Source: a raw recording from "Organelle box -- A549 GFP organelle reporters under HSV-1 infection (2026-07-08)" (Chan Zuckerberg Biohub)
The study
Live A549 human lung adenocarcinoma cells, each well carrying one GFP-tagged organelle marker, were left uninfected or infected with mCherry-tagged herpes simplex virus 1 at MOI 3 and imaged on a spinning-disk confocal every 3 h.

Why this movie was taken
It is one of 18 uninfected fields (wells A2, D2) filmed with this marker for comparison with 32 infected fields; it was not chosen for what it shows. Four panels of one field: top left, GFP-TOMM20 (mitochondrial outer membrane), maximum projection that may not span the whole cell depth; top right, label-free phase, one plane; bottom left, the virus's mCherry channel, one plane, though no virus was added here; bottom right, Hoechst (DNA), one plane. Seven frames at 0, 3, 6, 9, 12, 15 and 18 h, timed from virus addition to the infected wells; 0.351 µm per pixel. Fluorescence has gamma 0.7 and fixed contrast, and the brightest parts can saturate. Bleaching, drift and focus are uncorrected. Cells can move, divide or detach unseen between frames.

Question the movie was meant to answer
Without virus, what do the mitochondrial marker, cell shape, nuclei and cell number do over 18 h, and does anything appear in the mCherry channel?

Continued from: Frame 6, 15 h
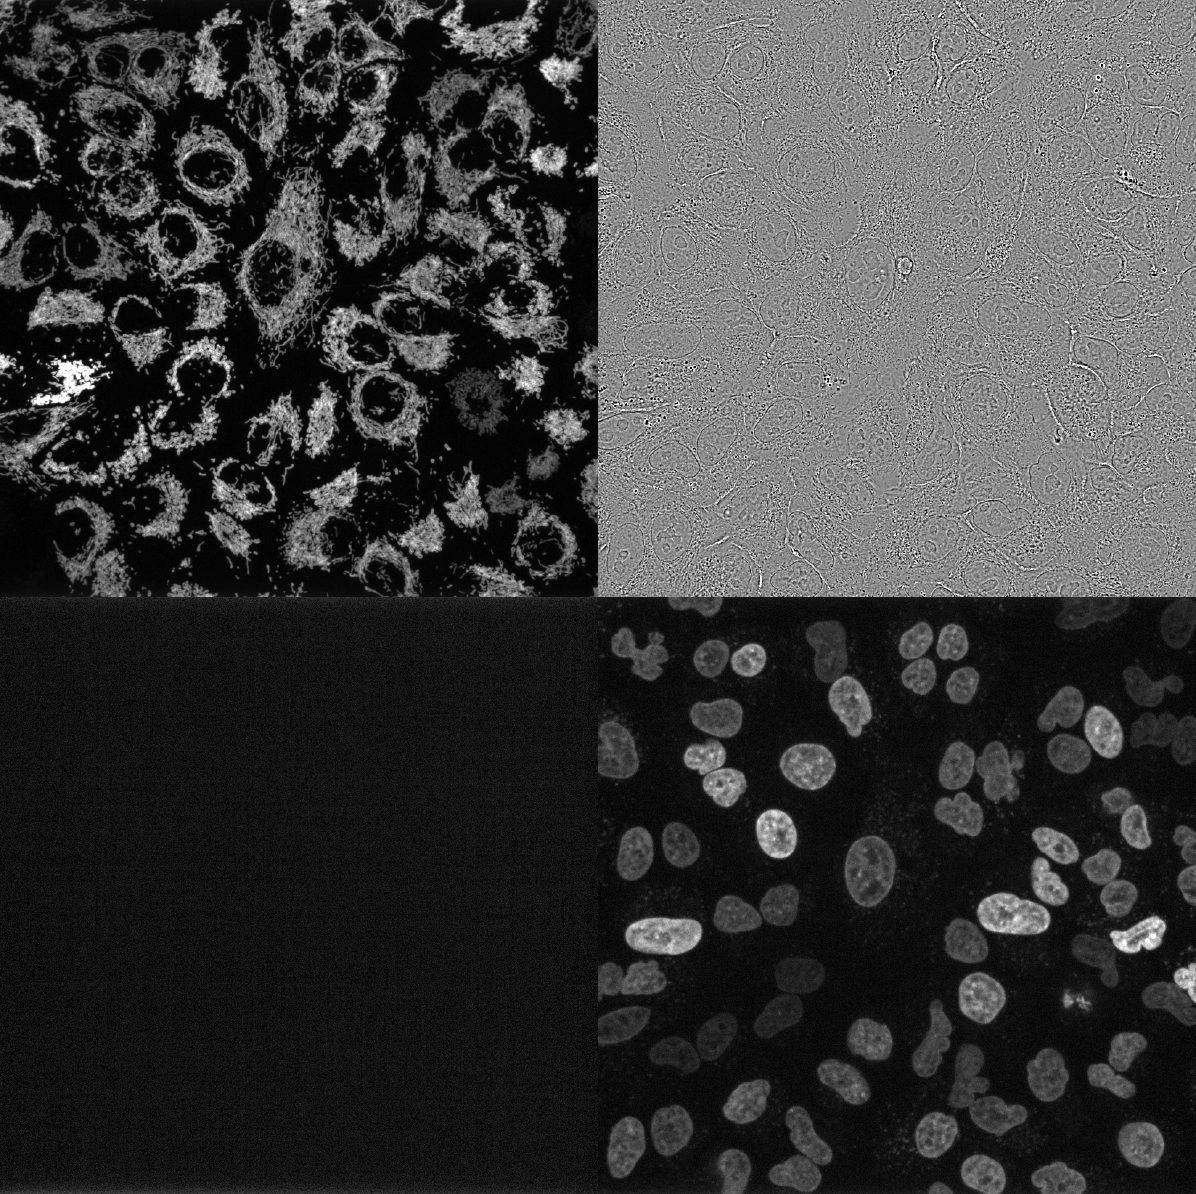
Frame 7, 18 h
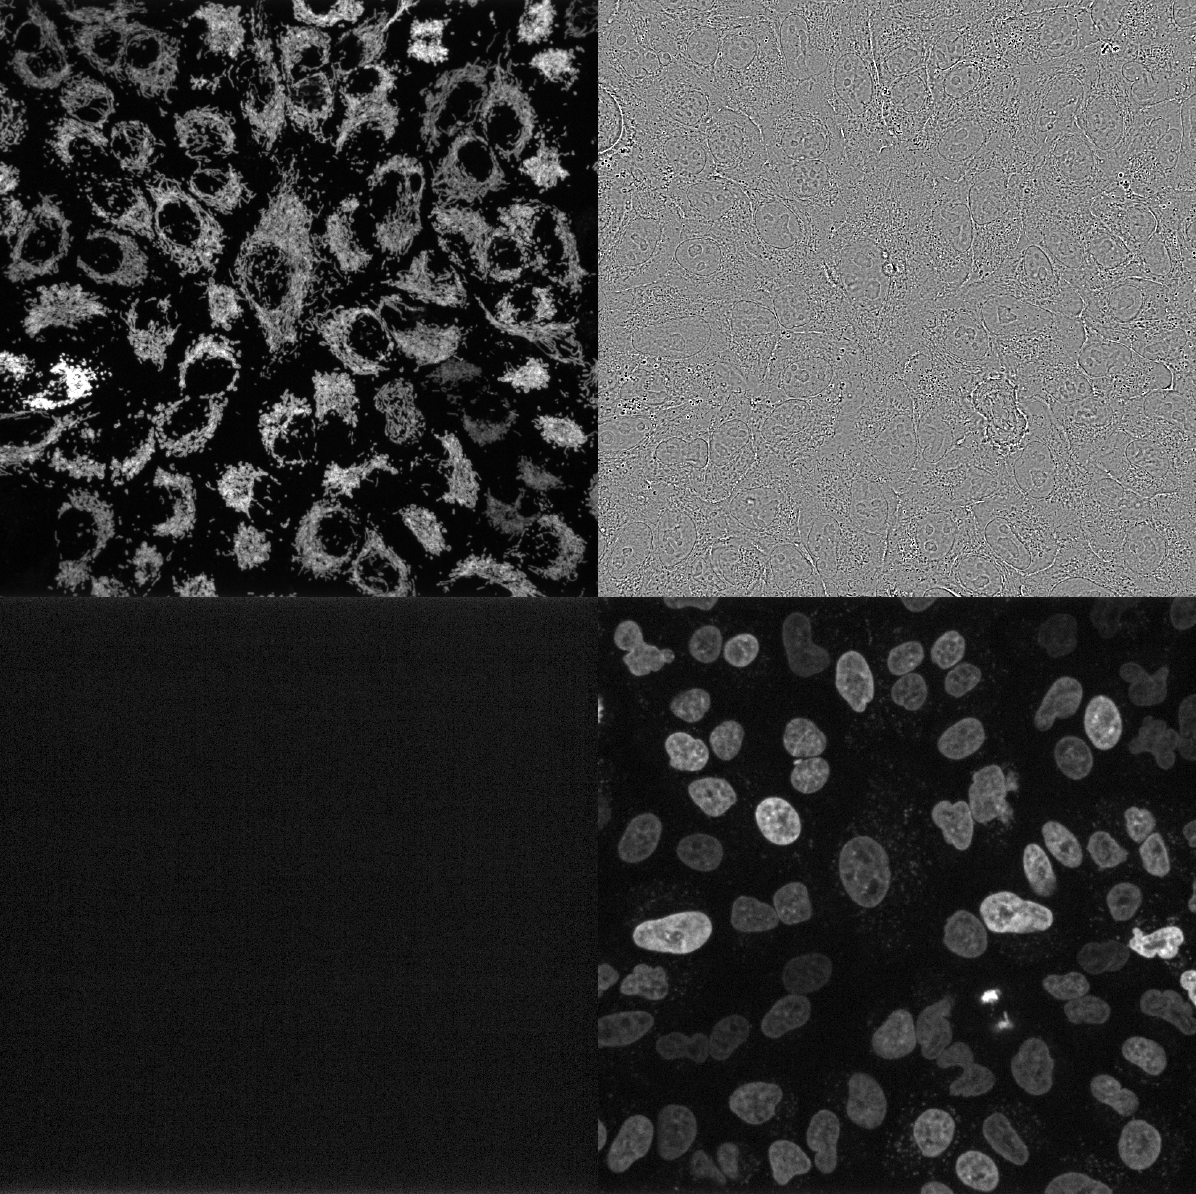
Division continues in the closed sheet. The mitotic cell with weak TOMM20 has become two interphase cells, both dim, so low expression is again inherited. Two large upper-left nuclei have each probably given way to a smaller pair, whose mitochondria already form short networks. Right of lower centre, a spread cell has rounded up around two compact, very bright chromatin masses about 11 µm apart. Its outline and its evenly packed TOMM20 network are pinched between the masses like an hourglass, as by a cleavage furrow, so it is in late anaphase or telophase rather than dying. Faint specks and a spur of chromatin between the masses suggest lagging chromosomes.

Mitochondria have become shorter and rounder in some cells, mainly in the lower half. The pair beside the former gap remains beaded, and the lower-centre cells that carried threads at 15 h now look granular, so the pair's state is no longer so unusual there. The large central cell has fewer long filaments than at 15 h, though about as many as at 0 h, and cells in the upper half keep their short threads. Fission may be locally outpacing fusion through crowding, nutrient depletion or light stress; focus could contribute. This change occurs without virus, and mCherry stays at background, so fragmentation alone would not mark infection.

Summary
Uninfected A549 cells crawl, spread and divide to fill open space, while fusion, fission and transport reshape the mitochondrial network that GFP-TOMM20 outlines. At 0 h, gaps took up about 13% of the field in phase, and most cells carried mitochondrial threads and short rods. Spreading cells, helped by new daughters, narrowed those gaps to about 5% by 6 h and 2% by 9 h and had essentially closed them by 12 h. Mitosis continued throughout, as in the upper cluster: condensed chromatin at 9 h became small interphase nuclei by 12 h. Division persisted in the closed sheet at 15 and 18 h, so contact had not arrested growth. Dim or bright TOMM20 signal generally passed to both daughters. Cells with short, rounded mitochondria were few at first; one daughter pair stayed beaded from 3 to 18 h, and a neighbouring cell beaded from 0 h passed the state to its own daughters. By 18 h more interphase cells in the lower half were granular. No death was confirmed; the rounded cell with two bright chromatin masses at 18 h is pinched between them, so it is in late mitosis.

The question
The movie answers this partly. Cell number rises clearly: a rough nuclear count goes from about 54 at 0 h to about 85 at 18 h, although cells crossing the field edge add error; automated counts in three other uninfected fields rise 1.5- to 1.7-fold. Cells become more tightly packed, and the median nuclear area, about 150 to 160 µm² up to 9 h, falls to about 135 µm² after further divisions. mCherry stays at background in every frame, except for faint, probably autofluorescent debris from 0 to 6 h, whereas an infected field at the same contrast shows bright mCherry from 9 h. Across the whole field, TOMM20 shows no clear shift up to 15 h; shorter, rounder mitochondria are clearest at 18 h in the lower half, and the change is modest. Uneven expression, projection depth and uncorrected focus leave its extent uncertain. One field and 3 h steps cannot establish the cause.

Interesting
1. The daughters beside the former gap kept beaded mitochondria, some hollow, long after dividing, and a neighbouring lineage did the same. Their fusion may be impaired, or they may be stressed; being adjacent, they may share an ancestor or a local condition. The persistent shape is fairly certain; the cause is not. Membrane-potential dye, OPA1 and mitofusin staining, and cells imaged only at the end would separate intrinsic defects from light stress.

2. Some nuclei stay deeply lobed or ragged, including one at the upper left from 0 to 18 h, and a bright pair at the right formed lobed straight after telophase and stayed so. Faulty chromosome segregation or a weak lamina could explain this, and it could confuse nuclear scoring in infected wells. A chromatin strand between separating masses at 0 h, and specks between those at 18 h, make segregation errors more plausible. The shape is clear; the cause is a guess. Lamin staining, DNA content and faster imaging of mitosis would test it.

3. Hoechst-positive specks outside nuclei become about eight times denser by 18 h, notably around the large central cell, while mean nuclear signal falls by about half. Specks also increase in three other uninfected fields, in both wells. They could be mitochondrial DNA, dye trapped in lysosomes, or mycoplasma. The increase is fairly certain; the identity is not. TFAM and lysosome co-labelling plus mycoplasma PCR would discriminate.

